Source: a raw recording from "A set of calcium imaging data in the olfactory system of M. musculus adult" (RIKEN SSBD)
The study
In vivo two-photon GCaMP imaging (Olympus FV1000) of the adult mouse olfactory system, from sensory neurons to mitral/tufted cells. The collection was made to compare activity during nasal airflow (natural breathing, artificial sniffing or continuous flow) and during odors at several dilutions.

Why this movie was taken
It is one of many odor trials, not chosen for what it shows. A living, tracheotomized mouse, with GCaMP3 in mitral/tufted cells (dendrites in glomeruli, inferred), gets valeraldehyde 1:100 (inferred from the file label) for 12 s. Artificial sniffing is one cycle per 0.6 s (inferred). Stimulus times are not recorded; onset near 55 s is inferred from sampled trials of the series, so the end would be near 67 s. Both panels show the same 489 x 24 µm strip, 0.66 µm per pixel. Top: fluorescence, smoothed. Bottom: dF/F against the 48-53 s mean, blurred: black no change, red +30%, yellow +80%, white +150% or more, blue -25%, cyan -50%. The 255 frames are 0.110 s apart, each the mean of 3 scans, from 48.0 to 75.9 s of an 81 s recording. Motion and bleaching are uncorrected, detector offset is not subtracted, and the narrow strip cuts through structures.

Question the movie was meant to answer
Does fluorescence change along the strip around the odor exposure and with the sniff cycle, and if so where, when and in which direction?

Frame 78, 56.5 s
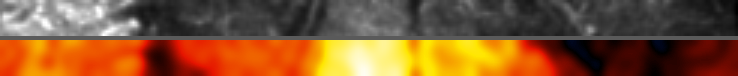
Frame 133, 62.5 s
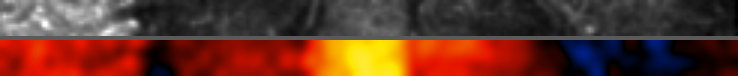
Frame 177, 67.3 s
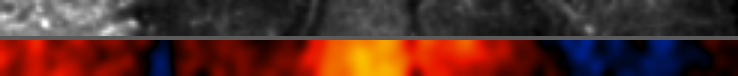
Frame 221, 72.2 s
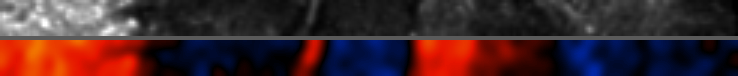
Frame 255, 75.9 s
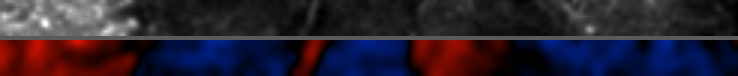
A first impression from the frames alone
After odor, sniff peaks in the tuft become larger than those at the end of odor, and its sniff swing stays enlarged. Seen, with values from the notes: tuft peaks were about +35-40% in the last odor sniffs, dropped to about +2% near 68.1 s, then grew over several sniffs to nearly +50% by 69.6 s. The sniff swing was about ±9% before odor, ±14% during it and still ±14% at 75.9 s. Inference: this is more than slow clearance, because the cells fall first and then respond more to each sniff. Candidates are release from lateral inhibition, a circuit off response, potentiated airflow drive, residual low-concentration odor reaching high-affinity receptors as they recover, or a delayed product of the aldehyde. Nasal mucus enzymes are known to convert aldehydes, so a metabolite is worth considering, but nothing in this movie shows one.

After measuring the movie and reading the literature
Odor response dips, then regrows after odor stops
In one brightly labelled patch of a mouse's smell center, each sniff peaked higher a few seconds after an odor stopped than in the last seconds of odor, in all four trials examined (one field of view, one odor), and the cause could not be tested.

What cannot be tested comes first: there is no odor detector trace, clean-air trial, other odor, lower dilution or sensory-axon recording, so the cause is open.

What is seen is secure for one field of view. A mouse breathing artificial sniffs receives valeraldehyde for about 12 s. When it ends, the most excited compartment goes quiet and settles below its starting level. The bright tuft at the left and the gap-side part of the right-hand partner dip, then regain sniff-locked activity over about 2 s and keep it for more than 8 s. In the tuft, post-odor peaks exceed those at the end of odor in 4 of 4 trials: 36 to 48% in the main movie, with the same order from sinusoid fits and in every tuft sub-block.

Several measurements narrow the claim. The near-zero value at 68.1 s is a trough. The swing per sniff exceeds the pre-odor swing but is about equal to that during odor. The partner regrows to less than its late odor response in 4 of 4. The odor-inactive right end rises about 4 points, so part of the tuft's gain may be strip-wide. In-plane motion, a missed sniff, clipping and scan averaging do not produce the result; depth motion was not measured.

Slow decay of the calcium signal is unlikely, because it falls before it rises. Slow clearance of odor is not excluded. Trials 8-10 start about 35% brighter in the tuft than trial 6, and similarly in the partner, but not at the right end. This could be residual activity, but it is a single-trial contrast; two other regions rise 14-22%, and the map does not significantly favor the post-odor over the odor pattern. Sniff phase in the tuft is later after odor in 4 of 4 relative to the right end, but less clearly relative to the gap.

My leading inference, about 40%, is weak leftover odor revealed as adaptation or inhibition relaxes. Sensitive mitral/tufted glomeruli can respond less at high concentrations, so a falling concentration could raise them. The brief fall below baseline in the partner is not predicted by washout alone. A circuit afterimage, airflow potentiation, valve artefact or aldehyde product remain possible.

Activity after odor is already known in kind (afterimage paper cited). This dip and regrowth was not found in passages I could read, but the probable source and afterimage papers could not be opened.

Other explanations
(a) Circuit afterimage, off response or release of lateral inhibition without residual odor, 30%. For: centre falls and the tuft rises after a brief dip in 4 of 4. Against: must explain sniff locking beyond 8 s and, if real, raised baselines in later trials. Needed test: local inhibitory block, axon imaging; cannot be run. Can combine with the leading explanation.
(b) Potentiated airflow drive, 10%. For: swing stays above pre-odor, and pre-odor swing is larger in trials 8-10. Against: sniff phase changes as well as amplitude. Needed test: clean-air trial; cannot be run.
(c) Delayed aldehyde product, 7%. For: enzymatic conversion of aldehydes in mucus is described (citing Nagashima and Touhara 2010); a late, different pattern. Against: nothing specific here. Needed test: enzyme inhibition or non-aldehyde odor; cannot be run.
(d) Second vapor pulse or rinsing artefact at valve switching, 10%. For: locked to offset in 4 of 4. Against: only the slow rise and long plateau, which are not decisive. Needed test: detector at the nostril; cannot be run.
(e) Motion, focus, bleaching or indicator decay, 3%. Against: in-plane shift is tiny, decay and bleaching do not produce a rise, and the regional pattern repeats in 4 of 4. Depth motion is not directly measured.

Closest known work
Nearest opened: PMC4219419 (passages). Same: mouse bulb, two-photon calcium imaging, long (15 s) odors, occasional mitral off responses. Different: individual cells; almost 1000 tufted cell-odor pairs showed no off responses; no sniff-by-sniff dip and regrowth in passages read. Left as new against it: sniff-locked regrowth above the late odor peak in one dendritic tuft, 4 of 4 trials in one field.
PMC3578271 (passages): transient OFF responses in juxtaglomerular cells; different cells and not sustained.
PMC11908152 (section): sensitive mitral/tufted glomeruli often respond less at high concentration, explained by inhibition; a possible mechanism, no offset regrowth in the section read.
PMC5960692 (passages): Drosophila post-odor patterns differ from the early odor response; cites Patterson et al. 2013.
Patterson et al. 2013 (PMC3761593): not available; its title, seen in a check, reports bulb odor representations persisting as an 'afterimage'. It may already contain this.
PMC5579037 (passages): odor conversion in mucus; no offset imaging in passages read.

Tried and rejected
In-plane motion (a check failed from a library argument). Missed sniff at offset. Peak sampling artefact (fitted peaks agree). Post-odor swing larger than during odor (about equal). Size from the gray panel (black level inflates it). Carry-over map being demonstrably closer to post-odor than odor map: interval spans zero, so dropped as proof. Carry-over as one uniform gain change: the right end did not rise. Searches for source and direct odor carry-over reports found none; passages of PMC4585128, PMC5517565, PMC9352350 and PMC8127944 gave no matching result.

